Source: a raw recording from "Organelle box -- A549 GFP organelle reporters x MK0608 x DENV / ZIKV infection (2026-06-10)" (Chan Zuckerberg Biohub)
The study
Live human lung adenocarcinoma cells (A549), each well carrying one GFP organelle marker and one mCherry virus reporter, are filmed with or without dengue or Zika virus, and with MK-0608, an inhibitor of viral genome replication, or its solvent DMSO.

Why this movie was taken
It is one of 16 fields of well D6 (Zika virus plus 30 µM MK-0608), part of a systematic collection and not chosen for what it shows. Fields of one well may overlap. Companion wells are Zika with DMSO, and uninfected with either treatment. Top left: GFP-G3BP1, a stress granule marker (maximum projection, perhaps not the cells' whole depth). Top right: label-free phase, one plane. Bottom left: mCherry pAL17, a Zika translocation sensor; from general knowledge, such sensors are anchored in the endoplasmic reticulum and move into the nucleus once cut by the viral protease. Bottom right: merge, GFP green, mCherry magenta. Spinning-disk confocal, 0.352 µm per pixel. Four frames, at 0, 6, 12 and 18 h after the first; filming began a few hours after virus was added, dose not given. Cells can move, divide or detach unseen between frames. Contrast is fixed, gamma 0.7; bright parts can saturate. Bleaching, drift and focus are uncorrected.

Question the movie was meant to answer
With virus and inhibitor both present, do the distributions of G3BP1 and the sensor, or the cells themselves, change over 18 h, and in which cells?

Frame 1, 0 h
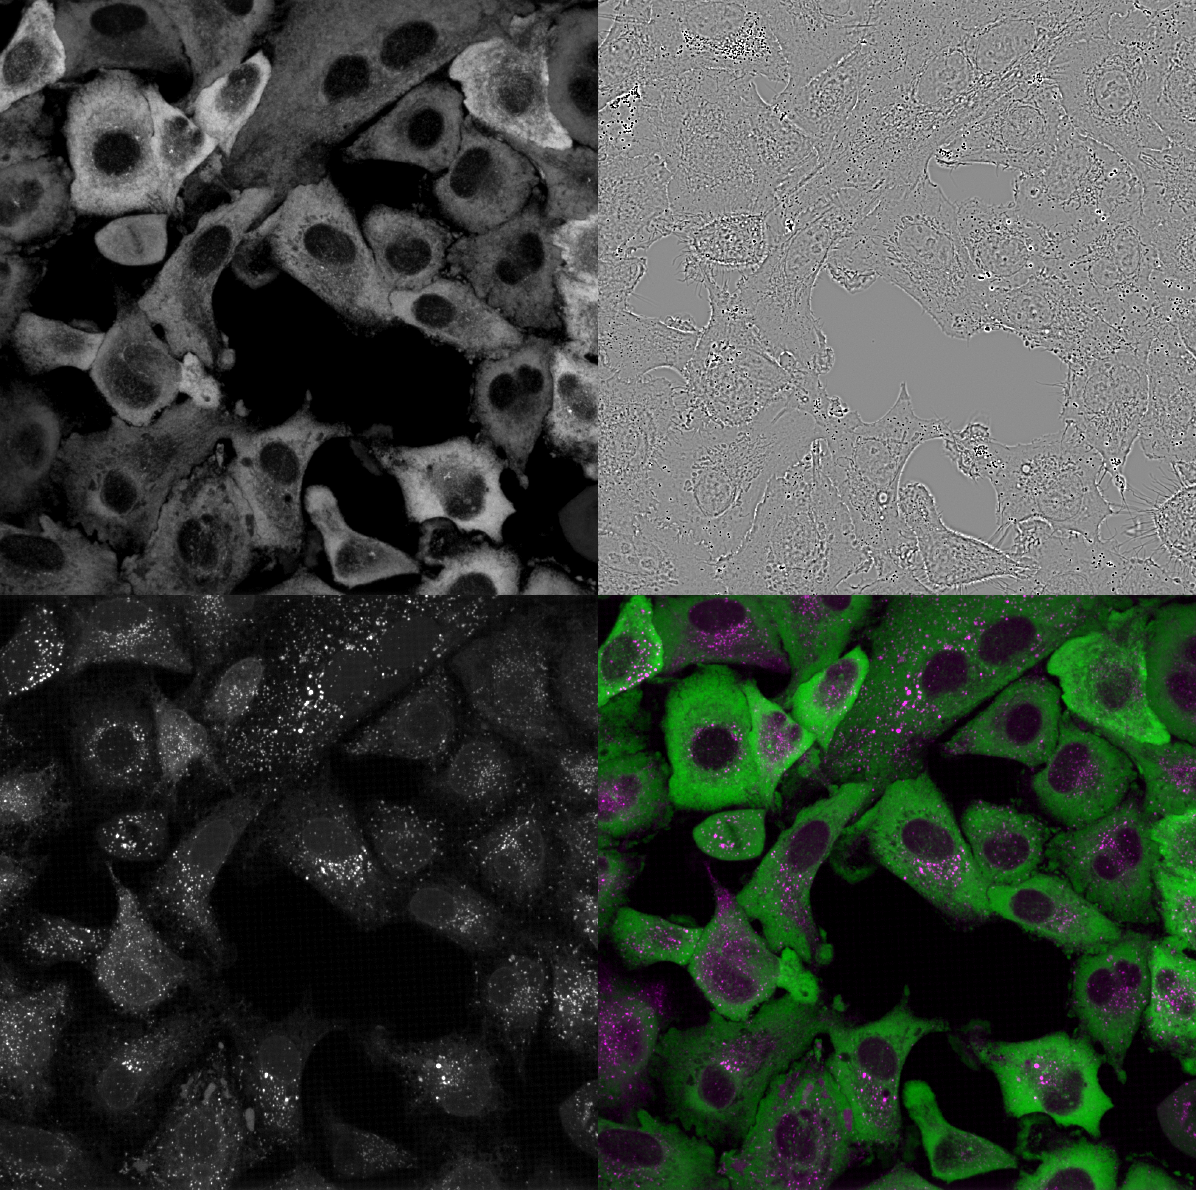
These A549 lung epithelial cells report on two points in Zika infection. G3BP1 is an RNA-binding protein that normally stays dispersed in the cytoplasm; when translation initiation stalls, it condenses with untranslated mRNA into stress granules, which flaviviruses are known to counteract. The sensor should stay on the ER until the viral protease cuts it, sending mCherry into the nucleus. MK-0608, a nucleoside analogue, blocks viral RNA synthesis, so little protease should accumulate; the test is whether the cells stay uncut and unstressed for 18 h.

At this point the cells look mostly unstressed. G3BP1 fills the cytoplasm and is largely excluded from nuclei, at levels that vary between cells; a few cells carry isolated small foci, short of a convincing stress granule response. The sensor has two pools: bright cytoplasmic puncta, often beside the nucleus, and a faint haze that outlines several nuclei with a thin rim, as an ER protein shared with the nuclear envelope would. The puncta may be aggregates or lysosomes, where mCherry survives acid; uninfected cells carry them too, so they are not a sign of virus. Nuclei hold weak signal, about equal to the haze around them, which is also the uninfected baseline.

The cells are spread in a patchy sheet with open gaps. One very large cell is apparently binucleate, and a few nuclei are already lobed. A small compact cell has no nuclear void, only a thin bar excluding G3BP1, probably a metaphase plate, so division seems to continue. None of this shows which cells took up virus.

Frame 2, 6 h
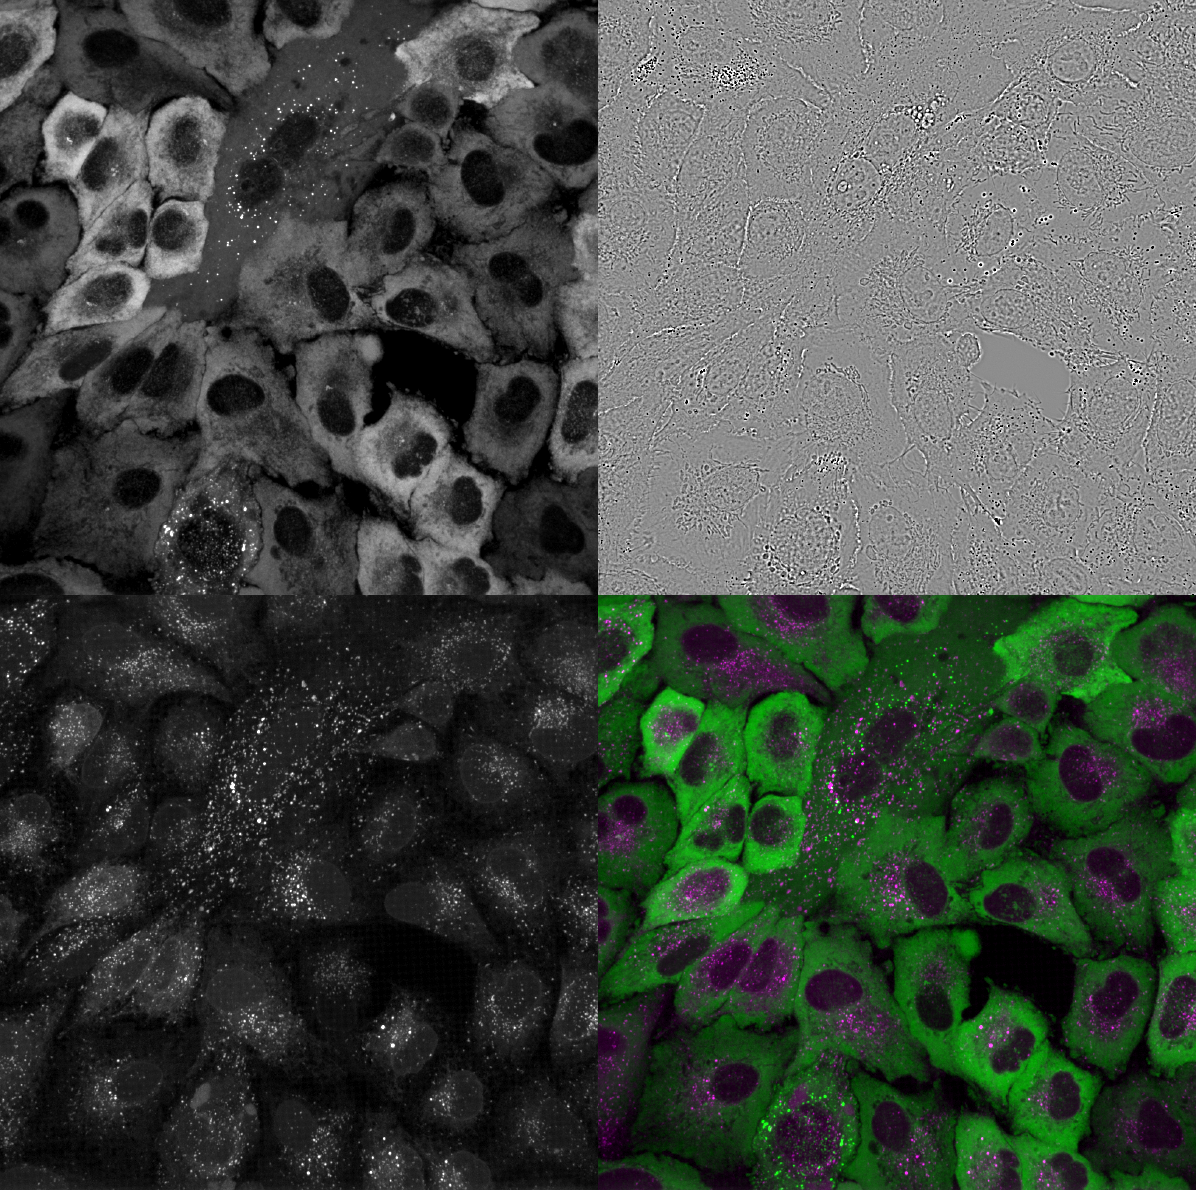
Two cells have condensed part of their G3BP1 into bright foci, while their neighbours keep it dispersed. One is apparently the giant binucleate cell, shifted since 0 h; the other is a large, granular cell whose G3BP1 was nearly smooth before. Its foci over the nucleus may lie above or below it in this projection. The foci, just under 1 µm across, meet sensor puncta little more often than chance would allow, so they are not the same bodies. They are probably stress granules, implying stalled translation initiation in these cells. Viral RNA activating PKR is one possible trigger. Stress peculiar to large, perhaps ageing cells is another, although a giant binucleate cell given the drug without virus kept its G3BP1 smooth. Drug toxicity alone is less likely, since no comparable cell appeared in two uninfected, drug-treated fields.

The sensor stays punctate and cytoplasmic, with no clear nuclear gain even in the two cells with foci, so viral protease activity is not evident.

The sheet meanwhile looks healthy: cells have spread and moved into the large gap, leaving a small remnant. Compact neighbouring pairs suggest recent divisions, though none was caught.

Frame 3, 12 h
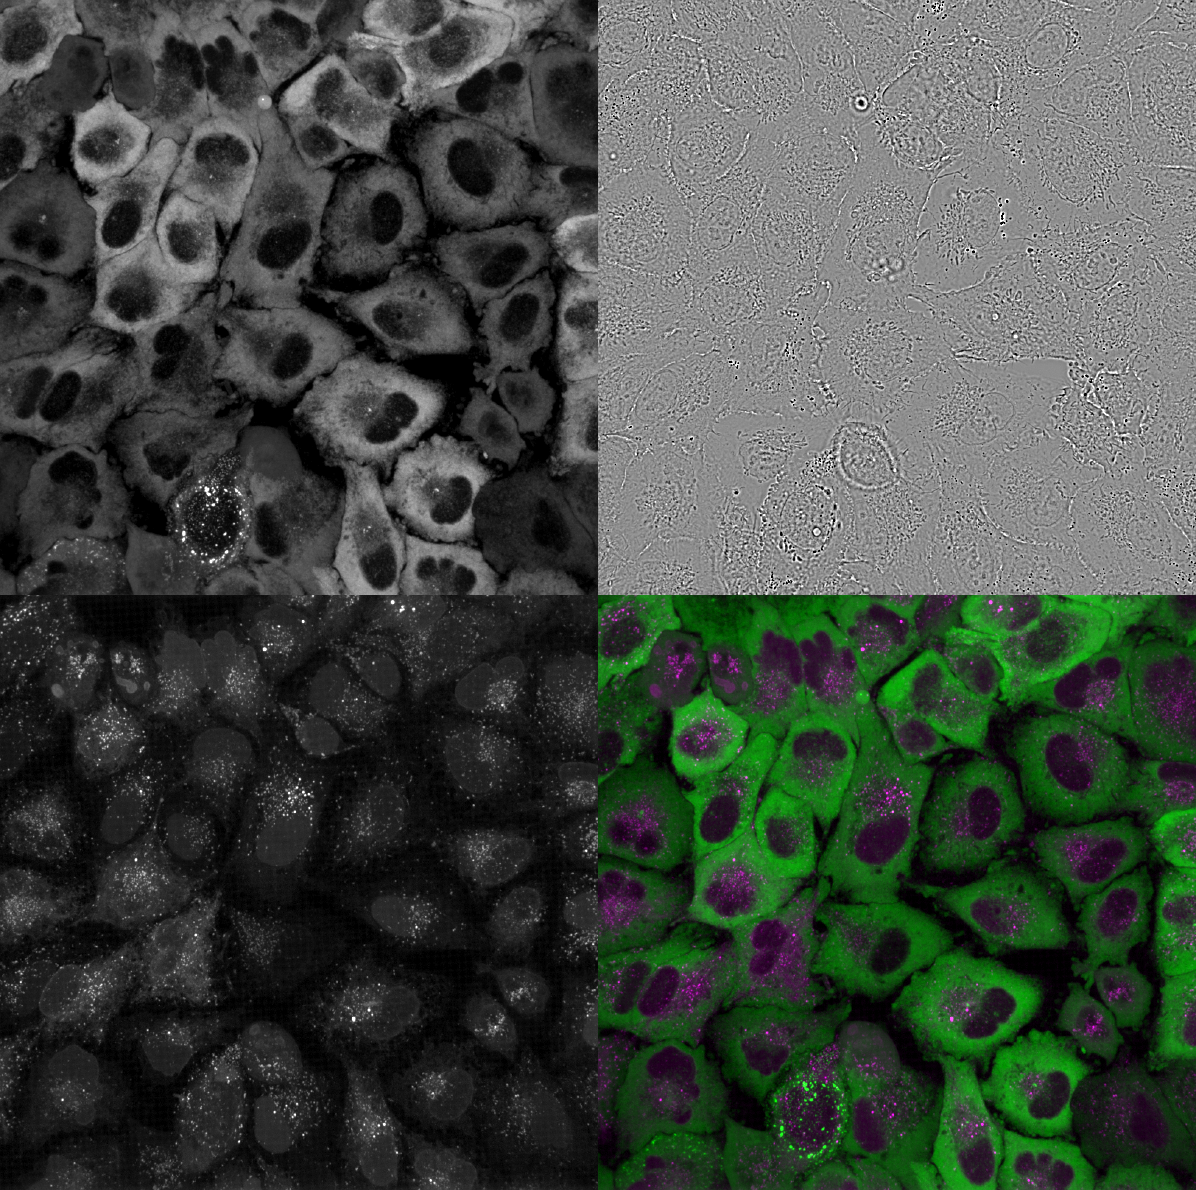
The sensor has begun to move into nuclei in about half of the cells, including cells with smooth G3BP1, and this is probably viral cleavage. Nuclei stand out as even discs, typically about 1.6 times the haze around them, against roughly equal at 0 h. Uninfected cells stay near equal at this time with or without the drug, so baseline leakage explains it poorly. The infected field without drug that served for comparison was further along, about twofold, which fits a drug that slows the virus without stopping it. Puncta remain.

The stress response stays confined to a few cells and does not track with the discs. The large granular cell still holds its G3BP1 foci six hours on, now gathered more tightly around the nucleus and some of them coarser, yet its nucleus has not formed a bright disc. If they are stress granules, its translation block is lasting or recurring. A cell at the field edge near it now carries fine foci too. The giant binucleate cell can no longer be identified where it lay, so it may have left, died or lost its foci.

Several nuclei are now deeply lobed, some curving around sensor puncta; uninfected cells also show lobed nuclei, so the shape alone does not report infection.

Two pairs of small cells show poorly cleared nuclei in the G3BP1 channel, probably daughters that have not yet re-established nuclear exclusion, so division likely continues. A smooth body beside the granular cell has a thick refractile rim, contains sensor puncta and lacks a nuclear void, probably a rounded cell, perhaps in mitosis.

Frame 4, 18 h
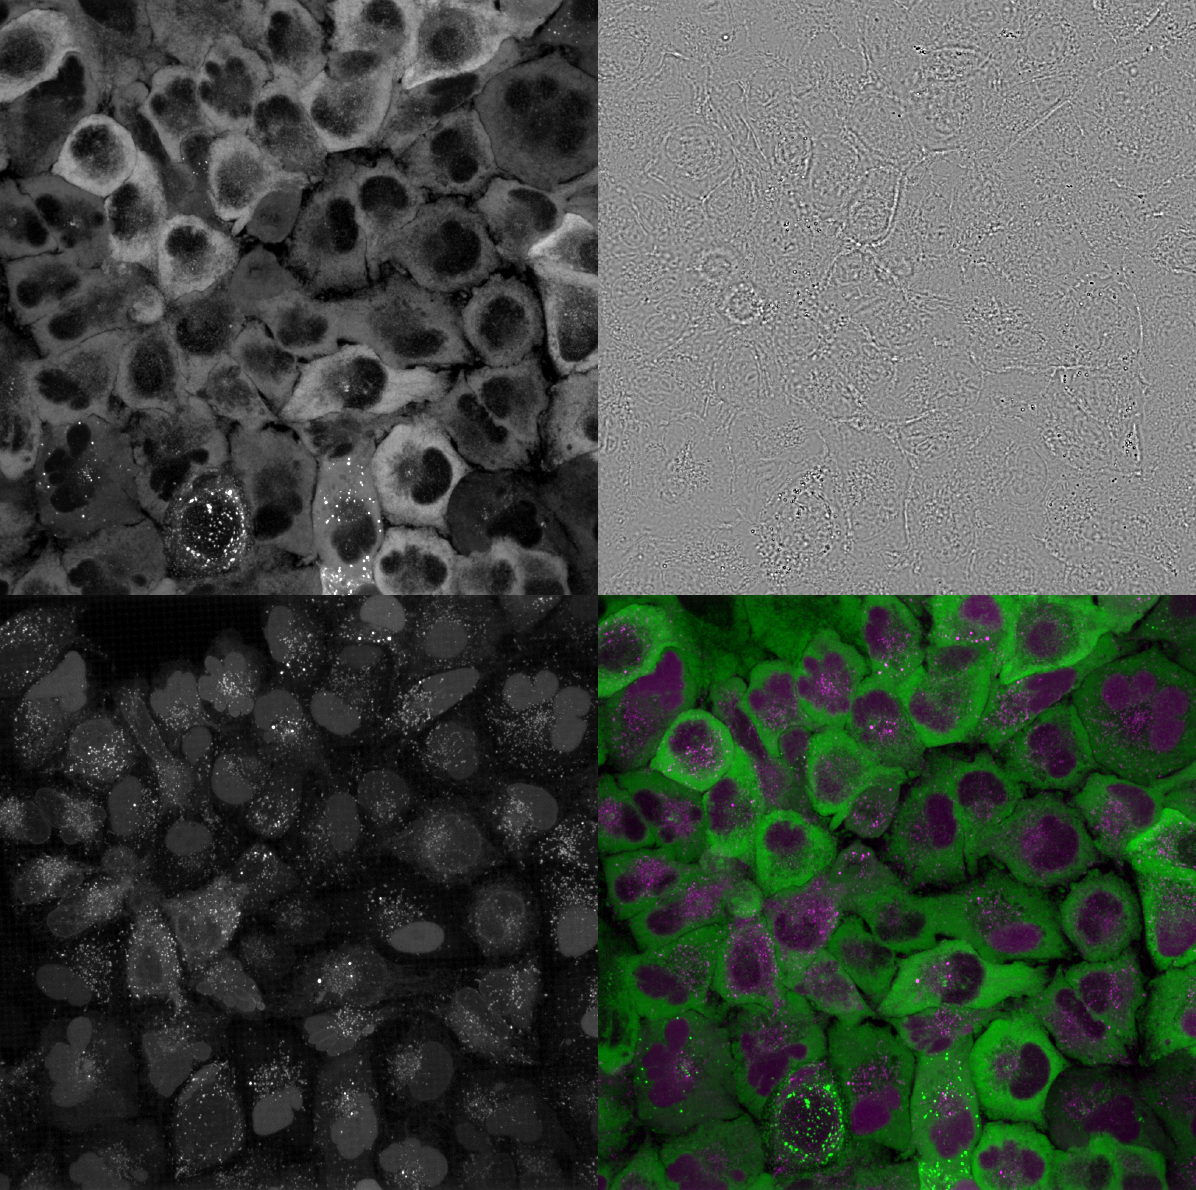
The sensor now fills most nuclei as clear, even discs over dimmed cytoplasm, as expected if viral protease is cutting it. In about two-thirds of the nuclei that could be measured the signal is at least 1.5 times that around them, and the typical nucleus is nearly twofold brighter. A second field of this well shows the same, while uninfected cells stay near equal with or without the drug, so slow leakage of mCherry or the drug alone explains it poorly. Virus has probably made protease despite MK-0608. Some cells keep a hazy, nuclear-rim pattern with no disc, so infection or cleavage is uneven, and puncta persist.

The stress response has reached new cells but still misses most of the sheet. An elongated cell that was nearly smooth at 12 h, a cell at the field edge below it and a cell with a lobed nucleus now carry discrete foci, and a cell in the opposite corner holds a few. They are probably stress granules marking a translation block; in other Zika-infected cells, too, only a minority carry them (PMC6613768). The elongated and lobed-nucleus cells also have bright nuclear discs, so stress and cleavage coincide there. Many disc-bearing cells keep smooth G3BP1, so cleavage does not oblige a cell to form foci. The granular cell keeps its foci while its nucleus stays faint. The fine foci near the field edge at 12 h can no longer be identified.

Lobed and indented nuclei are common, but uninfected cells have them as well.

The sheet has nearly closed, without evident widespread death.

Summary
G3BP1 condenses with untranslated mRNA when translation initiation stalls, so it reports stress. The sensor should release mCherry into the nucleus when viral protease cuts it, while MK-0608 should keep that protease scarce. At 0 h, G3BP1 was mostly dispersed, and the sensor lay in cytoplasmic puncta and an ER-like haze. By 6 h, a giant binucleate cell and a large granular cell had formed bright G3BP1 foci, probably stress granules, with no clear nuclear sensor gain. The granular cell also had foci at 12 and 18 h, closer around its nucleus; the giant cell could not be identified again. At 18 h, a few other cells carried foci while most stayed smooth. The sensor moved into many nuclei by 12 h and most by 18 h: the typical nucleus went from about equal to its surroundings at 0 h to 1.6 and nearly 1.9 times brighter, although puncta persisted. Meanwhile the cells spread, probably divided, and nearly closed the sheet without evident widespread death; open area fell from about 18% to 1%.

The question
Largely answered for the sensor, partly for stress. The sensor gained nuclear signal in many cells at 12 h and most at 18 h, including many with smooth G3BP1; the granular cell's nucleus stayed faint. A second field of the well agreed. Three uninfected fields, two of them with the drug, stayed near equal throughout, so the shift follows virus and probably reports protease made despite MK-0608. In one infected field without drug the shift was already under way at 6 h and G3BP1 foci were far more abundant at 12 and 18 h, suggesting that the drug delayed or weakened infection without preventing it. G3BP1 formed foci in two cells at 6 h and in a few further cells later; the uninfected fields showed no comparable cells, so the foci probably also follow infection, though few fields were compared. Lobed nuclei occur in uninfected cells too and cannot be assigned to virus. Viral RNA was not marked, and six-hour gaps prevent reliable tracking.

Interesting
1. Cleavage appears despite a polymerase inhibitor. In Vero cells, this compound (as 7DMA) keeps most of its potency if added up to about 10 h after infection, then loses it (PMC4862633). Partial suppression, late addition, or protease translated from incoming genomes could each explain the discs here. Confidence is good that cleavage follows infection, low for the reason. Test: vary drug dose and time of addition, and measure viral RNA and NS3 beside the sensor.

2. At 18 h the elongated and lobed-nucleus cells with new foci also have bright nuclear discs, while many disc-bearing cells stay smooth. Infection may permit stress granules without requiring them, as expected if the virus usually suppresses them. High G3BP1 does not suffice, since the brightest cells here stay smooth, yet bright cells form foci in another field of the well. Confidence is moderate, with few cells. Test: score foci against nuclear sensor, then stain eIF3 and add cycloheximide, which should dissolve true stress granules.

3. The granular cell shows foci at three successive time points without a strong nuclear sensor signal. Its stress may precede or be unrelated to protease activity, perhaps early sensing of viral RNA or senescence, though low sensor expression could hide cleavage. Confidence is low. Test: image every few minutes and stain phosphorylated eIF2α, viral RNA and a senescence marker.

